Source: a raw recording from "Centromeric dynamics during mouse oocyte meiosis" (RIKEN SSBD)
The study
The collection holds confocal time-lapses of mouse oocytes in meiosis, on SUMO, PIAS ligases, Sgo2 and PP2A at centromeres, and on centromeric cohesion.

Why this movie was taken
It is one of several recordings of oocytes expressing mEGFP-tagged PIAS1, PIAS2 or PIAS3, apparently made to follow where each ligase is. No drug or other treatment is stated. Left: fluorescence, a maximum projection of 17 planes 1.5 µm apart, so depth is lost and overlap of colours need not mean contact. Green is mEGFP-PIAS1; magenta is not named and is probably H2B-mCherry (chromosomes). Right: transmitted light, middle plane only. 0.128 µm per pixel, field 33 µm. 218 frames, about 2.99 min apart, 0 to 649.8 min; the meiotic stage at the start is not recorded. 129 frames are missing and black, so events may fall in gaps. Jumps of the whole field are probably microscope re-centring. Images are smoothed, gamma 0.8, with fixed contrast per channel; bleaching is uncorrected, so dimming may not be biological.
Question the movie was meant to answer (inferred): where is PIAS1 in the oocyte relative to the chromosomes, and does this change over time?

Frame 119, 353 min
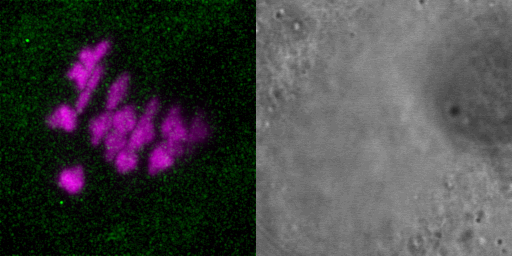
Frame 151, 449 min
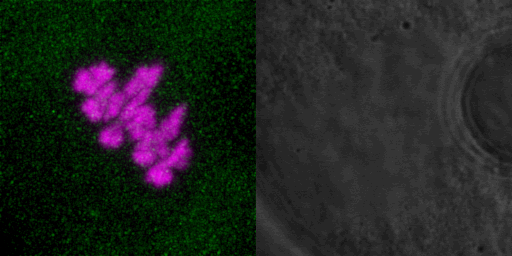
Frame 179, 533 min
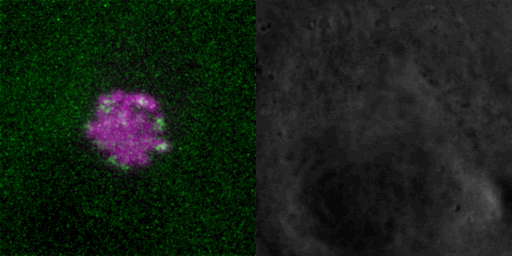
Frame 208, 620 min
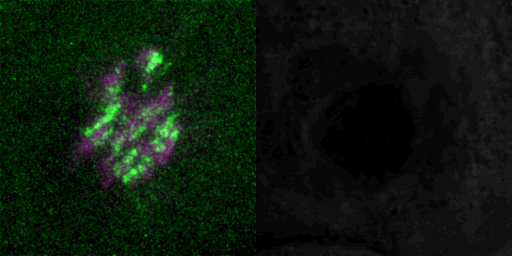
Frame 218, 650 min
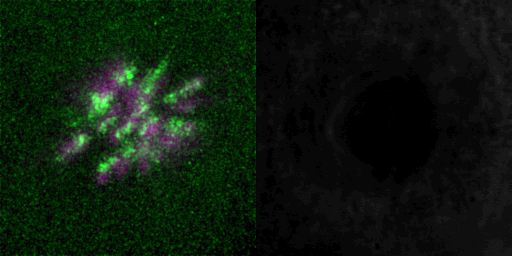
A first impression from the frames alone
PIAS1 starts returning to bivalents before homologs visibly separate. Seen: faint PIAS1 patches recur on joined bivalents at 461-476 min, none stood out at 449 min, and two sets are apart at 497 min. Established: cyclin B1 destruction begins during metaphase I in mouse oocytes. Inference: loading may report a pre-anaphase switch, so PIAS1 could act on cohesin, topoisomerase II or centromere proteins while homologs are resolving. The notes report that the lead differs among oocytes, from more than an hour to about none, which argues against a fixed clock.

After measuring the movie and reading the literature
PIAS1 can return before homologs separate
In two of four mouse oocytes, a tagged SUMO-attaching enzyme reappears as spots on the paired chromosomes before the pairs come apart (by at least 15 minutes in one and about 90 minutes in the other), while in the other two it is clear only after they have separated.

First, what is missing. The causal claim needs a CDK1, cyclin B1 or securin readout, an inhibitor test, and PIAS1 loss; none exists in these recordings. The claim of a general early return also fails a simple count: 2 of 4 oocytes.

PIAS1 is a SUMO ligase. Here the tagged protein fills the nucleus, leaves the chromosomes at nuclear breakdown, and later returns. In the main oocyte it returns before homologs visibly part. For hours of metaphase I the green over the chromosomes matches that beside them. Between 449 and 460 min it rises, while the band of joined bivalents keeps its shape. Spots go from 0-4 to 6, 13, 11 and 13 per frame, and their pattern repeats at 469, 472 and 475 min (correlation 0.28-0.42, against -0.01 to 0.14 earlier). The 460 min pattern does not match the 469 min one, and only one of the four frames beat every random mask placement, so 469 min is the secure onset. H2B brightness and sharpness barely change. Two sets are apart at 496 min.

L2 is clearer. Spots emerge at 431-437 min, reach 34-39 on joined bivalents, and travel with the homologs, which part between 529 and 541 min. Nearly two per bivalent suggests centromeres, which are not marked.

The other two disagree or are weak tests. In L13, clear spots follow separation, though two frames just before it have five each and implanted spots show that a weak signal could hide. In L10 the signal follows separation, but the spot test barely detects even its later signal.

Could the raw-data handling create this? A maximum projection can place cytoplasmic specks over chromosomes and hide separation in depth. Specks would not keep their places on moving chromosomes, and L2's lead far exceeds anaphase length. Missing frames blur the L14 lead (15-48 min) but cannot create the spots. No averaging was applied.

The cause is open. Binding appeared within a few frames after hours of rising background, which favours a change in affinity, and CDK1-bound cyclin B1 is lost during metaphase. Yet leads of about 15-48 min, about 90 min and none seen argue against tight coupling to anaphase, and overexpression crossing a threshold is a serious rival.

The nearest paper opened, on human PIAS-gamma, concerns mitosis. The probable source, Ding et al. 2018, could not be read; its title places the SUMO pathway after anaphase. What may be new is only the early start in 2 of 4 cells, and it may already be visible in that paper's figure.

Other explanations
1. Noise: rejected for L14 frames 158-160 and for L2 (spot null, persistence). <3%; frame 155 alone about 20%.
2. H2B bleed-through, focus, display scaling: H2B unchanged, earlier frames with equal H2B show no green, contrast fixed, persistence survives removal of red. <3%.
3. Homologs already parted but superposed in projection: L14 band keeps its shape and later separates largely in the image plane; L2's lead far exceeds anaphase length. A few minutes of hidden early anaphase at the end of the L14 window is possible. About 5%.
4. Rising tagged-protein level crosses a detection or binding threshold, with no cell-cycle switch: background rises in all four; the sharp L14 step argues against. About 35%, alone or contributing.
5. All four have a lead, hidden by noise in two. L13: implanting 20 spots at 40% of post-anaphase amplitude gives 3.4 counts, at 60% 7.0, at 80% 11.8; observed 1, 1, 2, 1, 5, 5. The last two frames (523, 526 min) exceed its baseline maximum of 4, so a weak late lead is possible (about 40%). L10: 40% gives 5.6 and 60% gives 10.1; observed mean about 2 over 19 frames, but its own post-anaphase frames gave only 3-6 against a baseline maximum of 6, so the spot test barely finds its positive case (about 25%).
6. Overexpression or imaging light stretches late metaphase: untested; L2 has the longest lead and separates latest. About 20%.

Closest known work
Nearest that I opened: PMC1762334 (in part): human PIAS-gamma is needed for timely anaphase and for topoisomerase II at centromeres. Same: a PIAS ligase acting before chromatids part. Differs: mitosis, another paralogue, knockdown rather than timing of loading. Left as new: live timing of PIAS1 loading on joined bivalents in 2 of 4 mouse oocytes.
PMC6416240 (opened in part): in mouse oocytes free cyclin B1 falls in late prometaphase, CDK1-bound cyclin B1 only in metaphase; permits a CDK1-linked change, no PIAS in passages read.
PMC9194678 (opened in part): PML co-localises with SUMO around chromosomes after meiotic resumption in mouse oocytes; no PIAS1 timing in passages read.
Not opened: Ding et al. 2018 (no PMC id found), same system, title places the SUMO pathway after anaphase. Abstracts only: PMC4268692 (worm mitosis, chromosomal SUMO rises in metaphase via GEI-17/PIAS and falls in anaphase); PMC5222697 and PMC6679583 (SUMO and GEI-17/PIAS in worm oocytes).

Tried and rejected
Automatic onset from a ring-normalised SD failed (infinite baseline). L13 mean mask-minus-ring green rises from about 425 min, well before separation, without spots; its cytoplasm is bright and uneven, so this was not counted, but it could be diffuse early loading. L10 linearised variance was too noisy. L10 frame-pair correlation was 0.14 +/- 0.08 over frames 100-138 and 0.12 in the last ten pairs: no rise before separation, but a baseline close to L2's value at onset. L2 frames 188-191 returned zero spots in a check because the ring test failed; images show bright spots. Implant amplitudes are scaled to detected post-anaphase spots, which biases them high in the noisy movies. L14's pre-separation counts (11-13) fit implants between 40% and 60% (7.0, 15.6), above the 27% from variance, so its relative amplitude is uncertain. PIAS3 L5 showed 9-39 faint spots per sampled frame without anaphase; bleed-through not excluded, not interpreted.

